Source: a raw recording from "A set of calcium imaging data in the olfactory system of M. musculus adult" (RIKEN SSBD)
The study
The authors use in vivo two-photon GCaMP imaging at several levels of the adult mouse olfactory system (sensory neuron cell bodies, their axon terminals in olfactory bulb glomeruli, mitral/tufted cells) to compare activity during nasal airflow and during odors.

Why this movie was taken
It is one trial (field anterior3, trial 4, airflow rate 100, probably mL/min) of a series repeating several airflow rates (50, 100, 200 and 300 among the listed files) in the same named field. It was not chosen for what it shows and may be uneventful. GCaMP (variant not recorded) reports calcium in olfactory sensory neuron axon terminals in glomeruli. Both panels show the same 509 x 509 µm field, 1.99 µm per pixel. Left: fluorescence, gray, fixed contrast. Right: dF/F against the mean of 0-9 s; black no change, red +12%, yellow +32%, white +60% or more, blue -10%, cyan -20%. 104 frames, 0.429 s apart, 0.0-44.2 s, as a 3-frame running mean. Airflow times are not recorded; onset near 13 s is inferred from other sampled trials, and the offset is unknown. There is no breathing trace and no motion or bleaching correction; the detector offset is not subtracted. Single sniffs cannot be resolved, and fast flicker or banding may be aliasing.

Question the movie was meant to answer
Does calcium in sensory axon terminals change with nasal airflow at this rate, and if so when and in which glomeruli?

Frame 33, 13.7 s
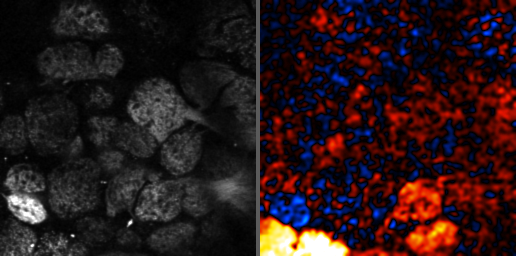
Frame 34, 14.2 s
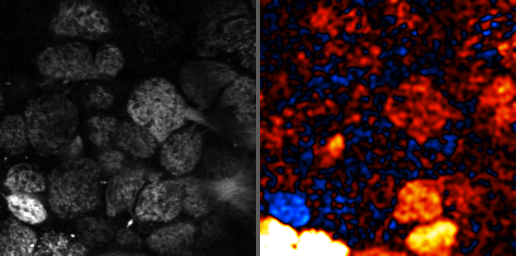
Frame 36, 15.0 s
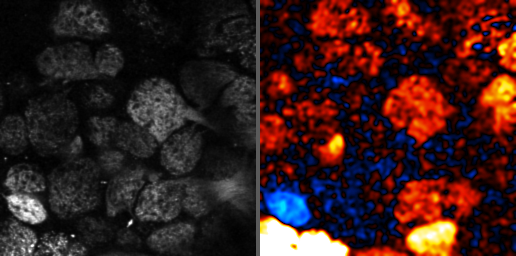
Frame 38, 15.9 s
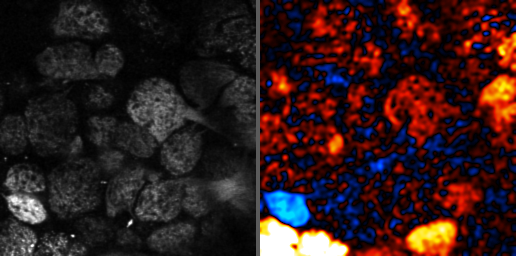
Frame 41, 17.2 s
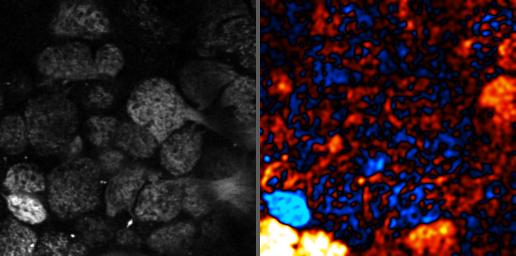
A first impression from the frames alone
Sensory axons of the brightest glomerulus lose calcium during the stimulus, without adapting. Frames: the whole interior falls, within its border, when neighbours rise (clear by 13.7 s). By the notes' raw readings it deepens to about -25% by 23.2 s, although most excitation has faded by 17.2 s, then turns upward near 23.6 s and is near baseline by 36.5 s. The dim glomerulus directly above barely changes, which argues against a broad focus change. The notes report the same suppressed glomerulus in other trials, deeper at higher rates. Established: GABA-B inhibition of these terminals is thought to be largely intraglomerular, so spread from the active neighbours is a poor fit. Inference: this receptor group may fire tonically at rest, perhaps to an ambient odor, and air dilution or flushing may silence it; local presynaptic inhibition or dopamine is the alternative. High resting fluorescence fits tonic calcium but does not prove it, because expression or axon density could also raise it.

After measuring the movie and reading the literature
Airflow dims one bright smell-input cluster
In all six recordings examined of one view of a mouse's smell centre, the brightest resting cluster of smell-nerve endings dimmed by about a fifth to two fifths during what is thought to be the nasal airflow, while some other clusters brightened, and then it recovered.

The cause is untested: there is no red reference, z-stack, cell-body recording, drug or no-airflow trial. What can be stated concerns one glomerulus, in one field, in 6 of 6 trials.

This glomerulus is much brighter at rest than the others. When nasal airflow apparently starts near 13.3 s, several glomeruli gain calcium signal, and this one loses it: -19% by 15-17 s, -30% at 23.2 s, and near baseline by 32-36 s. Core, rim and quadrants fall together. Shift correction does not alter the value, and the texture match to baseline does not return when brightness does, so the dimming does not follow a plane change. Imposed blur or lateral shift changes it by at most 2.3%. Display processing could alter the depth by a few points, not create the fall.

Depth is -22% at rate 50, -26 to -28% in three trials at 100, -31% at 200 and -40% at 300. With one trial at three of these rates, grading is suggestive. It is the only region that falls in every trial. 

The original reading needs one correction. Excitation has not all gone by 17 s; the lower-left glomerulus stays strongly active until about 23 s, then decays as the bright glomerulus recovers. The turning point is probably airflow offset.

The simplest biology is a sensory neuron type with raised tonic calcium that the stimulus turns down. Sensory-driven, glomerulus-specific basal activity is documented in awake mice (PMC13116878), and negative odor responses of mouse sensory terminals are documented (PMC7335155). Flow could act on the neurons, flush away an ambient odor, or carry an inhibitory trace odor; all would look the same. 

Inhibition of the terminals by excited neighbours is a serious rival. An on-off input predicts left-out trials somewhat better overall than a delayed copy of the lower-left response (R2 0.89 against 0.84), but the copy does better in the 50 and 300 trials. The glomerulus above dips 5-7% in three of four low-rate trials, yet rises 16-18% at 200-300. If the other neighbours have little tonic calcium, inhibition would leave no trace there.

The observation is solid; tonic calcium is likely; the flushing idea is only partly supported. The probable source paper (Iwata et al. 2017) could not be opened, so it may already show negative airflow responses. What is left as new against the papers opened is the repeatable, stimulus-locked fall in sensory terminals with airflow. Decisive tests: image cell bodies of this receptor type, block GABA-B and D2 over the bulb, and compare purified with room air.

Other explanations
1. Presynaptic inhibition (GABA-B or dopamine D2) from the excited lower-left pair or the wider network, about 33%. For: adjacent; a low-passed copy of lower-left excitation with one gain explains 87% of variance across rates, 92% with a gain per rate; it beats the on-off input in the left-out 50 and 300 trials. The glomerulus above also dips 5-7% in 3 of 4 trials at rates 50-100. D2 inhibition of olfactory nerve terminals is established. Against: the one above rises 16-18% at 200-300, when this one falls most, and the right one changes little; low tonic calcium could hide inhibition there. PMC7335155 calls GABA-B inhibition of these terminals largely intraglomerular. 
2. Focus or lateral motion, about 5%: shift correction, texture not following the dimming, neighbours and recovery argue against; no z-stack. 
3. Blood absorption, pH or another non-calcium change, about 5%: -40% in one glomerulus while others rise is a poor fit; no red reference. 
4. Bleaching, display saturation or processing, under 2%: full recovery; saturated pixels removed; black level changes depth by only 2-3 points. 
5. Smaller dips elsewhere (g200 -5 to -11%, dim110 -5 to -10% at rates 50-100) may be undershoot or weaker forms of the same effect; they reverse at 200-300.

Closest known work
Nearest opened: PMC13116878 (2026, passages): awake-mouse glomeruli have stable, unequal basal calcium sustained by spontaneous and airflow-driven sensory firing and cholinergic input; nostril plugging lowers it; clean air at 300 mL/min has no group effect, though some glomeruli rise or fall slightly during the air/odor manipulations. Left as new: a stimulus-locked, repeatable fall in sensory terminals of one glomerulus, deeper at higher flow. 
PMC7335155 (2020, passages): inhibitory responses were easier to detect in glomeruli than in sensory cell bodies. Same: negative responses in mouse sensory terminals. Differs: odor, not airflow. 
Inagaki et al. 2020, 'Widespread inhibition, antagonism, and synergy in mouse olfactory sensory neurons in vivo': seen as a reference, not opened; likely the strongest precedent for odor inhibition. 
PMC6597857 (passages): clean-air inhalation suppresses some tufted and mitral cells; other cell types. 
PMC7304284 (passages): D2 presynaptic inhibition. PMC1282456, PMC2695638 and PMC7443284 could not be opened.

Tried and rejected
Drift, blur and lateral shift, clipping and black level, bleaching (recovery), focus change tracking the dimming. Other consistently suppressed glomeruli: none. On-off versus neighbour-driven model: favours on-off overall, but not in the 50 and 300 trials, so not decisive. Onset latency (detected 13.7-14.6 s against 13.3 s for excitation in most trials, with false early crossings at 11.6 and 12.4 s) depends on noise and a 3-frame mean and was not used.

